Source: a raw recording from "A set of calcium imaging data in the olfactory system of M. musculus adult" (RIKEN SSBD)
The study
In vivo two-photon GCaMP imaging of sensory neurons, their axon terminals in olfactory bulb glomeruli, and mitral/tufted cells. The collection was made to compare activity during nasal airflow (natural breathing, artificial sniffing or continuous flow) and during odors at several dilutions.

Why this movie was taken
It is one odor trial of a series, fenchone at 1:100 (dilution inferred from the file name), in a living, tracheotomized mouse, with artificial sniffing at one cycle per 0.6 s (inferred). GCaMP3 reports calcium in mitral/tufted cells (dendrites in glomeruli, inferred). Both panels show the same 509 x 509 µm field, 1.99 µm per pixel. Left: fluorescence in gray, lightly smoothed. Right: dF/F against the mean of 48-53 s, 4 µm blur: black no change, red +30%, yellow +80%, white +150% or more, blue -25%, cyan -50%. 88 frames, 0.429 s apart, 3-frame running mean, from 39.9 to 77.3 s of an 81 s recording. Stimulus times were not recorded; onset near 55 s is inferred, offset unknown. No motion or bleaching correction; detector offset not subtracted. Sniffs are not resolved; fast flicker or banding may be aliasing.

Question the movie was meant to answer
Does fluorescence change around the presumed odor period, and if so where, in which direction, when and for how long?

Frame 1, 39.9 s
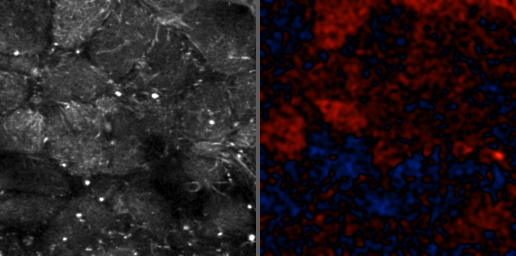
The mitral and tufted cells here send apical dendrites into glomeruli of the olfactory bulb, and their tufts fill the rounded, finely fibrous territories packed side by side; thin bright processes thread some of these territories and cross the gaps between them. From other work, each glomerulus collects axons of sensory neurons expressing one odorant receptor. Those axons release glutamate onto the tufts, while periglomerular and other local interneurons excite, inhibit or gate them. Depolarization admits calcium, which GCaMP3 reports, although resting brightness also depends on expression and the amount of dendrite in focus. The darker gaps probably contain blood vessels and unlabelled cells; the compact bright spots are of uncertain identity.

Fenchone should recruit only glomeruli whose receptors bind it, and inhibition may suppress others, on top of any drive from the artificial sniffs, since airflow alone can excite sensory neurons mechanically.

About 15 s before presumed odor onset, the tufts are not at one fixed resting level. Several whole glomeruli sit modestly above their own 48–53 s level, while neighbours sit slightly below it. The match to glomerular outlines suggests shared ongoing or airflow-driven input, probably, though slow drift, bleaching or small focus shifts could contribute. The fine speckle is mostly noise.

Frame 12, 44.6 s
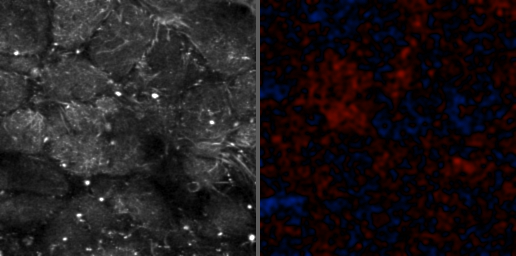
The mitral and tufted cell tufts are fluctuating glomerulus by glomerulus, well before the presumed odor. The raised glomeruli at 39.9 s mostly fall toward their reference level within one to two seconds, while the lower central-left tufts, initially under their reference, rise above it by 40.8 s and then fade. One near the lower right edge falls to reference by 41.6 s and rises again, by about 5%, at 42.5–42.9 s. The field is close to baseline at 42.9 s; by 44.6 s two adjoining central-left territories are raised again by 6–7%, while one above them has dipped slightly.

These reversals weaken my earlier suggestion of slow drift or bleaching, which would not lift neighbours at different times. In two repeat fenchone trials the left-edge and central-left tufts start in the same raised and lowered states at this moment, so part of the pattern is timed by the protocol rather than spontaneous. The lower central-left tufts also carry a weak ripple of about 1.5 s, the alias expected if 0.6 s sniffs are sampled every 0.43 s. Airflow-driven sensory axons are therefore the likeliest shared input, as airflow contributes to resting glomerular activity in awake mice (PMC13116878). Such changes, within about 20%, are the background any fenchone response must exceed.

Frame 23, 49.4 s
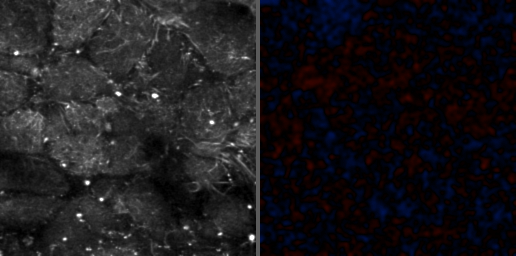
The tufts keep drifting in and out of activity one glomerulus at a time, still before the presumed odor. The two central-left glomeruli raised at 44.6 s lose most of their excess within about a second, while a rounded glomerulus to the right dips, is lowest near 46.8 s, and returns to its reference or slightly above by 49.4 s. The bright-resting glomerulus at the upper left is below reference in most of these frames, including now, so not all share one time course.

The localized dip probably reflects a lull in tonic glutamate input to those tufts or local inhibition; calcium alone cannot separate these, and a small focus shift remains possible. The weak, more widespread lowering around 47.6 s could be a shared lull or aliased sniffing.

The quieter field from 48.5 s is partly built in, because these frames fall within the 48–53 s reference, so it does not prove that the circuit has calmed. No glomerulus shows a strong, sustained response yet.

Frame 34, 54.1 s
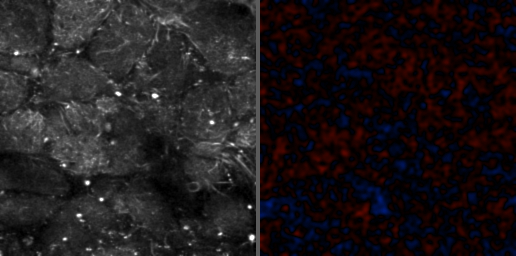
The tufts are still in their pre-odor state. Activity wanders weakly among glomeruli, and none mounts a strong, sustained response by 54.1 s. At 50.2 s many upper and middle glomeruli dip together by a few percent. At 51.9–52.4 s the upper central-left tufts rise about 4%, and so does the bright-resting upper-left glomerulus that was low at 49.4 s. Both lose most of this excess by 53.2 s, when part of the central-left one falls below reference.

Within a glomerulus, such brief rises probably reflect shared bursts of sensory or local excitatory input. The broad dip suggests a common influence such as airflow, but aliased sniffs or focus drift could also produce it. Below center, a lowered wedge beside a raised patch at 54.1 s, next to a bright dendritic patch, is down only about 3%. The tissue there has not moved sideways measurably, so this is more likely ordinary fluctuation than displacement.

The faint, scattered elevation at 53.2–54.1 s lies outside the reference window but stays within earlier fluctuations, so it is not evidence that fenchone has arrived.

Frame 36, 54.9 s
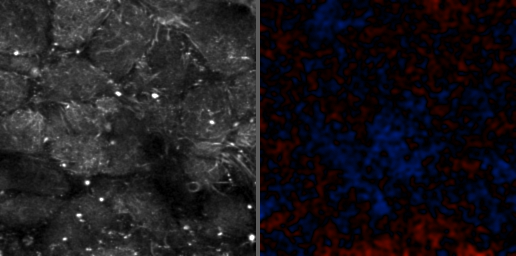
The mitral and tufted cell tufts begin to diverge by region around the presumed odor onset. Tufts along the lower edge rise by about 5% at 54.9 s, having been near reference at 54.5 s, and a fibrous patch there brightens in the fluorescence itself. Over the same interval a broad central region falls 3–5% below reference: it is patchy at 54.5 s, then spreads across the dim central glomerulus and the dark gap beside it. The bright-resting upper-left glomerulus drops by about 3% at 54.5 s and stays low.

The lower-edge rise is a candidate first excitation by fenchone, probably through glutamate from activated sensory axons. It appears at the same moment in two repeat trials, which a chance fluctuation would not do. Because each frame is scanned downward, the odor may simply have arrived while the last lines were being recorded, so the lower edge need not respond before other glomeruli.

The central decrease ignores glomerular borders, begins before the rise, is no larger than earlier fluctuations and does not recur in the repeats. It is therefore probably background rather than interglomerular inhibition. The lowered wedge below center is equally small, and the tissue has not shifted sideways.

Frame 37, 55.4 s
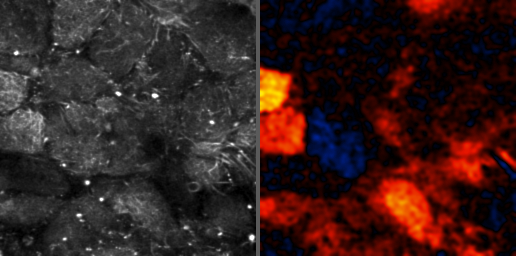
Fenchone has now probably engaged the circuit: within one frame, a subset of glomeruli is strongly excited while another falls. The mitral and tufted tufts of two neighbouring glomeruli at the left edge brighten in the fluorescence itself, the upper by about 65% and the lower by about half that. An elongated glomerulus below center joins them at roughly 45%, and weaker rises appear to the right and at the upper edge. Two repeat trials show the same set rising in the same frame, so the response is timed by the stimulus. The sharp borders fit receptor-specific sensory axons releasing glutamate onto shared tufts. Unequal amplitudes could reflect receptor affinity, local circuitry or differing baselines; the running mean blurs onset order.

Beside the lower left glomerulus, the central-left territory drops modestly along its outline, supporting interglomerular inhibition or lost tonic input. The diffuse central decrease at 54.9 s has largely reversed, so it was not sustained suppression. The earlier lower-edge rise may simply be a later-scanned part of the frame. Paired light–dark streaks along fibers at right suggest slight tissue movement, which cannot explain the whole-glomerulus rises.

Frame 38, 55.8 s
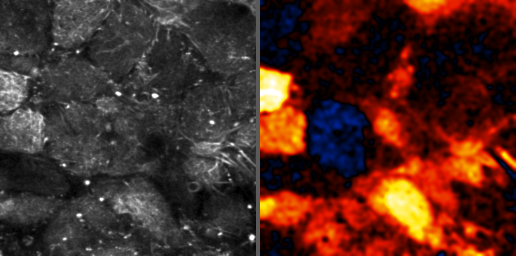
The fenchone-activated glomeruli are still gaining excitation, and the suppressed one now responds as a unit. Calcium in the tufts of the upper left-edge glomerulus climbs beyond 100% above reference and the elongated glomerulus below center reaches about 100%, while the lower left-edge one lags at roughly half that. A small oval glomerulus right of the suppressed territory and one at the upper edge also strengthen. Probably sensory glutamate release is continuing, amplified by excitation shared among sister tufts, and GCaMP3 is integrating the calcium. The running mean stretches any abrupt onset into a ramp.

The decrease in the central-left glomerulus has not deepened much, but it now fills a sharply bounded territory touching excited neighbours. That makes tissue shift unlikely and favours local inhibition or lost tonic drive, though the movie cannot separate these.

Weaker elevation spreads around the lower glomeruli. It may come from weakly recruited tufts, passing dendrites or out-of-focus light. The lower-edge rise has persisted, so it now looks like part of the response.

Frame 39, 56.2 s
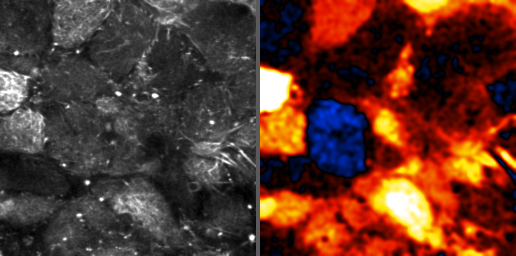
The fenchone response is deepening in both directions and recruiting another glomerulus. Tufts in the bright-resting glomerulus at the upper left, only faintly raised at 55.8 s, now reach about 30% across their whole territory. This later rise could mean weaker or slower sensory input, or excitation through local circuits. The upper left-edge glomerulus passes the 150% display ceiling, as does the core of the elongated one below center. The small oval glomerulus and the narrow fibrous strip above it also gain calcium.

The lower left-edge glomerulus barely changes, at about 60%, but this is not a plateau. Undoing the three-frame averaging gives a single burst near 100% whose calcium signal is already halving from frame to frame, about as expected for GCaMP3 decay. Its tufts were probably driven only for the first sniff or two before drive failed or local inhibition closed them; two repeat trials show the same brief burst.

The central-left glomerulus falls further, to about 17% below reference in its upper part and 10% in its lower part, within the same outline. Loss of tonic glutamate or inhibition would let its tufts clear calcium. In other work, suppressed tufts nearly always showed reduced glutamate input too (PMC8059884), which favours lost drive. Weak new dips at the right edge and beneath the left-edge pair are still within background fluctuation.

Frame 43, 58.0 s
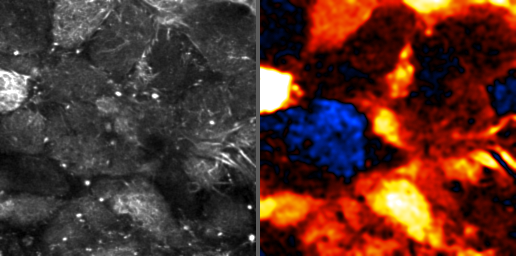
The lower left-edge glomerulus is silent again while its upper neighbour stays at the display ceiling. Its tufts pass from about 60% above reference to 30% at 56.7 s and 10% at 57.1 s, reach reference by 57.5 s, and at 58.0 s sit about 4% below it beside the suppressed central-left glomerulus. The tufts dim in the fluorescence too. Much of this gradual fall is averaging and GCaMP3 decay, so the excitation itself probably ended about a second after it began.

Most other excited glomeruli persist, so odor offset is not the cause, and the same transient in two repeat trials argues against a coincidental spontaneous burst. Feedback inhibition of the tufts, presynaptic inhibition of sensory terminals or fast receptor adaptation could end the drive; the movie cannot choose among them.

The elongated glomerulus slips below the ceiling, to about 115%, hinting at adaptation, while the upper-left one holds near 40%. The upper left-edge glomerulus peaks near 57.1 s in the fluorescence and has barely begun to fall. Suppression in the central-left glomerulus continues, about 20% in its upper part and 10% in its lower. The right-edge dip persists in place at about 6%, so I no longer treat it as mere fluctuation.

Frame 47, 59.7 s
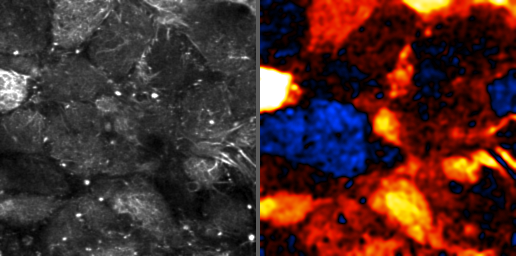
The lower left-edge glomerulus passes from ended excitation into suppression. Its tufts were patchily just below reference at 58.0 s, are about 9% lower across most of the territory by 58.8 s, and reach 12% below at 59.7 s, nearly matching the suppressed central-left neighbour. Clearance of the earlier calcium alone should only return them to baseline, so tonic glutamate release has probably fallen, or inhibition outweighs excitation. Repeat trials show the same burst followed by a deeper dip, so the biphasic course belongs to the stimulus and not to a spontaneous burst.

The elongated glomerulus below center declines steadily from near the ceiling to roughly 70% above reference, and the upper-left and lower-left excited territories ease more gently. Receptor adaptation or growing feedback inhibition could explain this. The upper left-edge glomerulus is still at the ceiling of the map, but its fluorescence has eased to about 85% of its peak rise, so it is adapting too, only more slowly.

The glomerulus beside the right-hand fibers fell from its early peak near 85% to about 64% at 58.0 s and then regains a little, to about 70%. The brief recovery argues against uniform bleaching or a simple odor offset.

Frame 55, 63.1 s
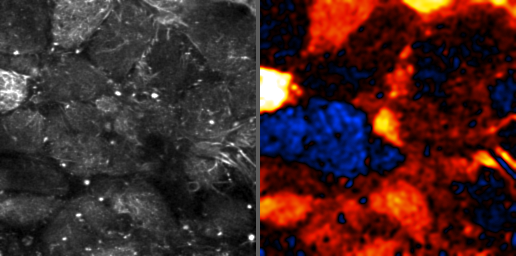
The glomerulus beside the right-hand fibers now loses much of its response, about four seconds after the lower left-edge one did. Its tufts hold near 70% above reference at 60.1 s, are down to about 30% by 61.0 s and then stay at about 25%, dimming in the fluorescence too. A sideways tissue drift of well under a micrometer has developed, but realigning the tissue leaves the fall unchanged, so displacement does not explain it. Local or presynaptic inhibition could cut its drive so quickly. In repeat trials this glomerulus fades gradually to a similar level, so the abruptness belongs to this trial. From 61.4 s, patches of the dim territory below it slip slightly under reference, perhaps as their own weak drive ends.

The elongated glomerulus instead declines smoothly, to about half its 59.7 s elevation, fitting receptor adaptation or growing feedback. The small oval one dips at 61.0 s but recovers. The upper left-edge glomerulus remains mostly saturated in the map, although in fluorescence its rise has fallen to about 70% of its peak. Odor offset still looks unlikely.

Suppression in the central-left glomerulus persists, and the wedge at its lower corner fills in, probably as more tufts lose drive.

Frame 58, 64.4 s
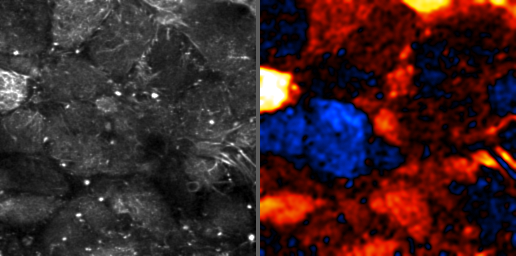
Excitation is fading in four glomeruli while suppression of the central-left one deepens, so the fenchone response is shifting balance rather than simply ending. The small oval glomerulus slides from about 65% above reference at 63.1 s to 55% at 63.5 s, 40% at 64.0 s and 35% now. The upper-left glomerulus eases to just under 20%, and the elongated one continues its slow decay, consistent with adaptation or feedback. The upper left-edge glomerulus is declining too: only about 60% of its territory still reaches the display ceiling, and in fluorescence its rise is about two-thirds of its peak.

As the oval glomerulus falls, tufts in the upper part of its suppressed neighbour sink further, to roughly 20–25% below reference. If the oval glomerulus were the main source of that suppression, its neighbour should have begun to recover. More probably, both lose excitatory input together or receive a common increase in local inhibition. Slight focus drift is a weaker alternative, given the sharp borders. The lower-left excited territory is nearly steady near 40%, so a general odor offset is not yet evident.

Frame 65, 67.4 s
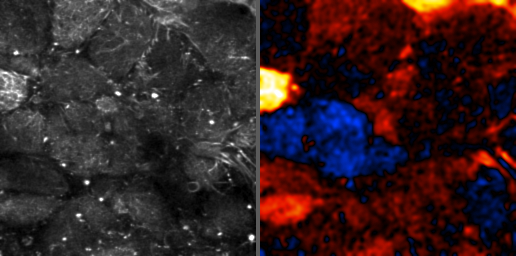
Excitation now weakens in several glomeruli together, while suppression of the central-left glomerulus persists. Between 67.0 and 67.4 s, calcium falls in the small oval glomerulus, in the remnant of the elongated one, beside the right-hand fibers and in the lower-left territory, which had held above 40% until now. The upper left-edge glomerulus continues the decline it began near 58 s. Almost none of its core still reaches the display ceiling, and in fluorescence its rise is half of its peak.

The shared timing makes odor offset or a common loss of drive more plausible than before, and in two repeat trials excitation also gives way together from this moment. Strong activity remaining at the left and upper edges means the offset, if it is one, has only just reached the tufts.

The oval glomerulus had regained about 40% by 66.6 s before falling to about 20%, so its 64 s drop was not a lasting step. The elongated one had already faded gradually, to about 10%, consistent with adaptation or feedback. Suppression eases slightly in the upper central-left tufts but persists in the adjoining wedge, so lost excitation has not yet restored their tonic drive.

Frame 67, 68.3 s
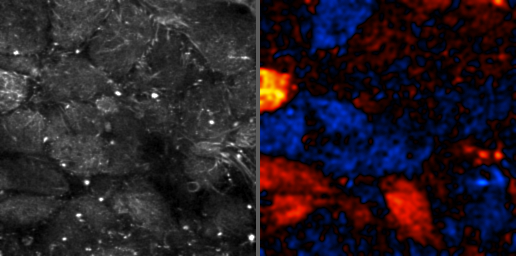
Fenchone-driven excitation now loses its common input, while two territories brighten as the others fall. The upper left-edge tufts drop from near 120% to roughly 60% above reference and dim in the fluorescence. The upper-edge glomerulus was still near 50% at 67.8 s but has only traces left by 68.3 s, and the small oval one returns to baseline. The upper-left glomerulus passes through reference to about 10% below it. The same collapse at the same time in two repeat trials makes odor offset much likelier than the brief lull, about 12 s after onset; GCaMP3 decay and averaging would make it look gradual.

Meanwhile, the elongated glomerulus, down to about 10% at 67.4 s, climbs to about 25% within the same outline: it is reactivated, not newly recruited. The dim territory beneath the lower left-edge glomerulus, which had crept up to 5–8% during the odor, jumps to about 15%, as it does in the repeats. This looks like a true off-response, perhaps through release from inhibition or from receptor blockade, and such rises argue against bleaching or uniform dimming.

Suppression eases in the upper central-left tufts but extends toward the dim center, so reduced input or inhibition outlasts the excitation.

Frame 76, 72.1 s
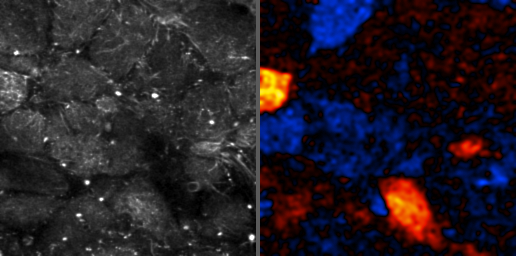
The bulb settles into a post-odor pattern instead of returning uniformly to rest. Tufts of the elongated glomerulus gain further calcium, reaching roughly 40% above reference by 68.7 s and holding there. The upper left-edge glomerulus bottoms out near 50–55% at 68.7 s, climbs back to about 70% by 69.6 s and stays near there. Both rebounds and plateaus recur in repeat trials, so my reading of a lost common input was too broad.

GCaMP3 decay alone should have lowered both over these four seconds. Both also carry a ripple of about 1.5 s, aligned across trials, as expected of aliased 0.6 s sniffs. Each sniff therefore probably still drives them, through residual odor or airflow; free-running recurrent excitation alone would not follow the sniffs.

The formerly excited upper-left glomerulus instead undershoots to about 17–20% below reference from 69.6 s, and the upper-edge one dips about 12% at 69 s but recovers by 71 s. Reduced tonic glutamate release or inhibition thus outlasts excitation in some tufts. The lower-left territories fade close to baseline, while suppression in the upper central-left tufts eases after 70 s. The fibers at right show a modest, compact rise of about 20% that also recurs. Lateral displacement does not explain it, or the narrow dark wedge beside the elongated glomerulus: both persist when the tissue is realigned.

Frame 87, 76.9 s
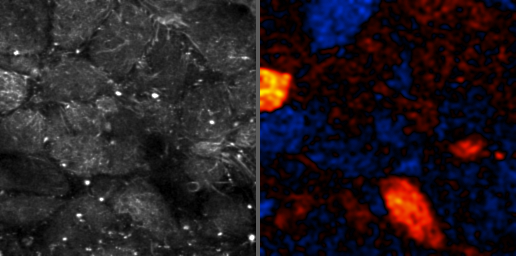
The bulb is recovering one glomerulus at a time, with suppression lifting sooner in some tufts than in others. In the upper central-left tufts it is still clear through 74.3 s, briefly firmer at 73.0 s, then fades until much of the territory is near reference by 76.9 s. The lower left-edge glomerulus eases only partly, from about 13% to 8% below, and the upper-left one stays about 15% below, recovering slightly after 74 s. These unequal time courses favour glomerulus-specific loss of tonic glutamate or inhibition over bleaching or a uniform focus drift.

The two strongly active glomeruli hold on. The upper left-edge one keeps its plateau near 60–75%, and the elongated one declines only slightly, to about 35%. The dark wedge beside the latter fades while its tufts stay bright, so the two are not linked by a border shift. GCaMP3 decay is too fast to sustain such plateaus, and their sniff-period ripple continues, so residual odor or airflow drive probably does too. About 22 s after presumed onset, the circuit has not returned to its pre-odor pattern.

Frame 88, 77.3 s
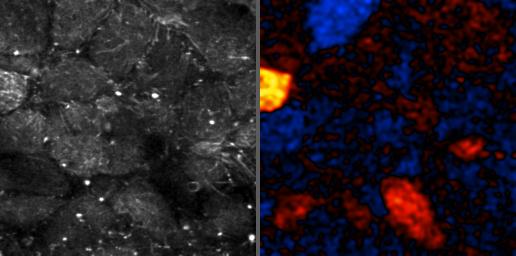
The elongated glomerulus loses more calcium, from roughly 35% to 25% above reference, continuing its slow decline, so whatever drives its tufts is probably waning; repeat trials end the same way. Otherwise the post-odor pattern holds: the upper left-edge tufts keep their plateau near 70%, rippling as before, and the upper-left glomerulus is still suppressed and slightly lower again, near 16% below reference, so its recovery after 74 s was not steady. Weak rises in the lower-left tufts are within background fluctuation. The faint dark wedge beside the elongated glomerulus is visible again, but the tissue is now almost exactly back in place, so displacement is an unlikely cause.

Over the movie, some glomeruli were excited from about 55 s, for about a second to beyond the end, while others were suppressed, and the elongated one faded and then reactivated near 68 s. Probably receptor-specific input set which were excited, and lost tonic drive or local inhibition shaped the rest. Without a recorded offset or an airflow-only trial here, residual odor, off-responses and airflow drive cannot be separated.

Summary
Mitral and tufted cell tufts in each glomerulus share glutamate input from sensory axons, normally expressing one receptor type, while local interneurons inhibit them; GCaMP3 reports the resulting calcium. From 39.9 to about 54 s, whole glomeruli wandered within roughly 20% of reference, partly in step with the sniffs. At 54.9–55.4 s several territories rose together. The upper left-edge glomerulus passed 150% by 56.2 s, as did the core of the elongated one below center. The central-left glomerulus fell, its upper part reaching 20–25% below reference by 64.4 s. The lower left-edge glomerulus fired one brief burst of about a second, then was suppressed. Other responses, including the upper left-edge one, faded at different rates until a broad collapse at 67.0–68.3 s, probably odor offset.

The elongated glomerulus, almost back to rest, then rose again to about 40% in the same territory: it was reactivated, not newly recruited. The upper left-edge one dipped and regained about 70%. A dim territory beneath the lower left-edge glomerulus showed a brief off-response of about 15%. At 77.3 s the first two remained raised, the upper-left one was suppressed, and central-left tufts were near reference.

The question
Yes: fluorescence changes around the presumed odor period, in both directions, by glomerulus. Compare 54.9 s with 58.0 s: rises fill the upper left-edge, upper, oval and elongated glomeruli, while the central-left one falls and the lower left-edge one has already finished. Excitation lasted from about one second to beyond 77.3 s; central-left suppression lasted from about 55 s to 75–77 s. Two repeat trials show the same glomeruli, directions, onset frame and collapse near 67–68 s, so the changes follow the stimulus and imply about 12 s of odor. Slow bleaching and a sideways drift below one micrometer do not explain them. Stimulus times are missing, averaging blurs onset, the map ceiling hides the highest peaks, and without an airflow control in these trials the fenchone and airflow parts cannot be separated.

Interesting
1. The elongated glomerulus faded to about 10% by 67.4 s, then rose to 40%. In the repeats it faded less, to about 55–60%, dipped at offset and settled at the same 40%. Its post-odor level is thus reproducible although its adaptation is not. Release from inhibition, or residual odor at a lower, less inhibiting or less adapting concentration, could set it. Confidence is high for the two phases, low for mechanism. Test with recorded odor valves, several durations and dilutions, and GABA receptor block.

2. Three glomeruli with bright resting tufts, raised wholly or partly at 39.9 s (central-left, lower left-edge, upper-left), were later suppressed, two after excitation. Tonic, perhaps airflow-driven, input may provide activity that can be removed; elsewhere, suppressed tufts nearly always show reduced glutamate input (PMC8059884). Confidence is moderate, because dips are easier to detect in bright tissue. Test by stopping airflow and imaging glutamate and sensory terminals alongside tufts.

3. The upper left-edge and elongated glomeruli held post-odor plateaus that carry a 1.5 s ripple aligned across trials, the alias expected of 0.6 s sniffs. This favours residual odor or airflow delivered by each sniff over recurrent excitation alone. Confidence is high for persistence, moderate for sniff coupling. Test with faster imaging, measured odor clearance and a change of sniff rate after the odor.

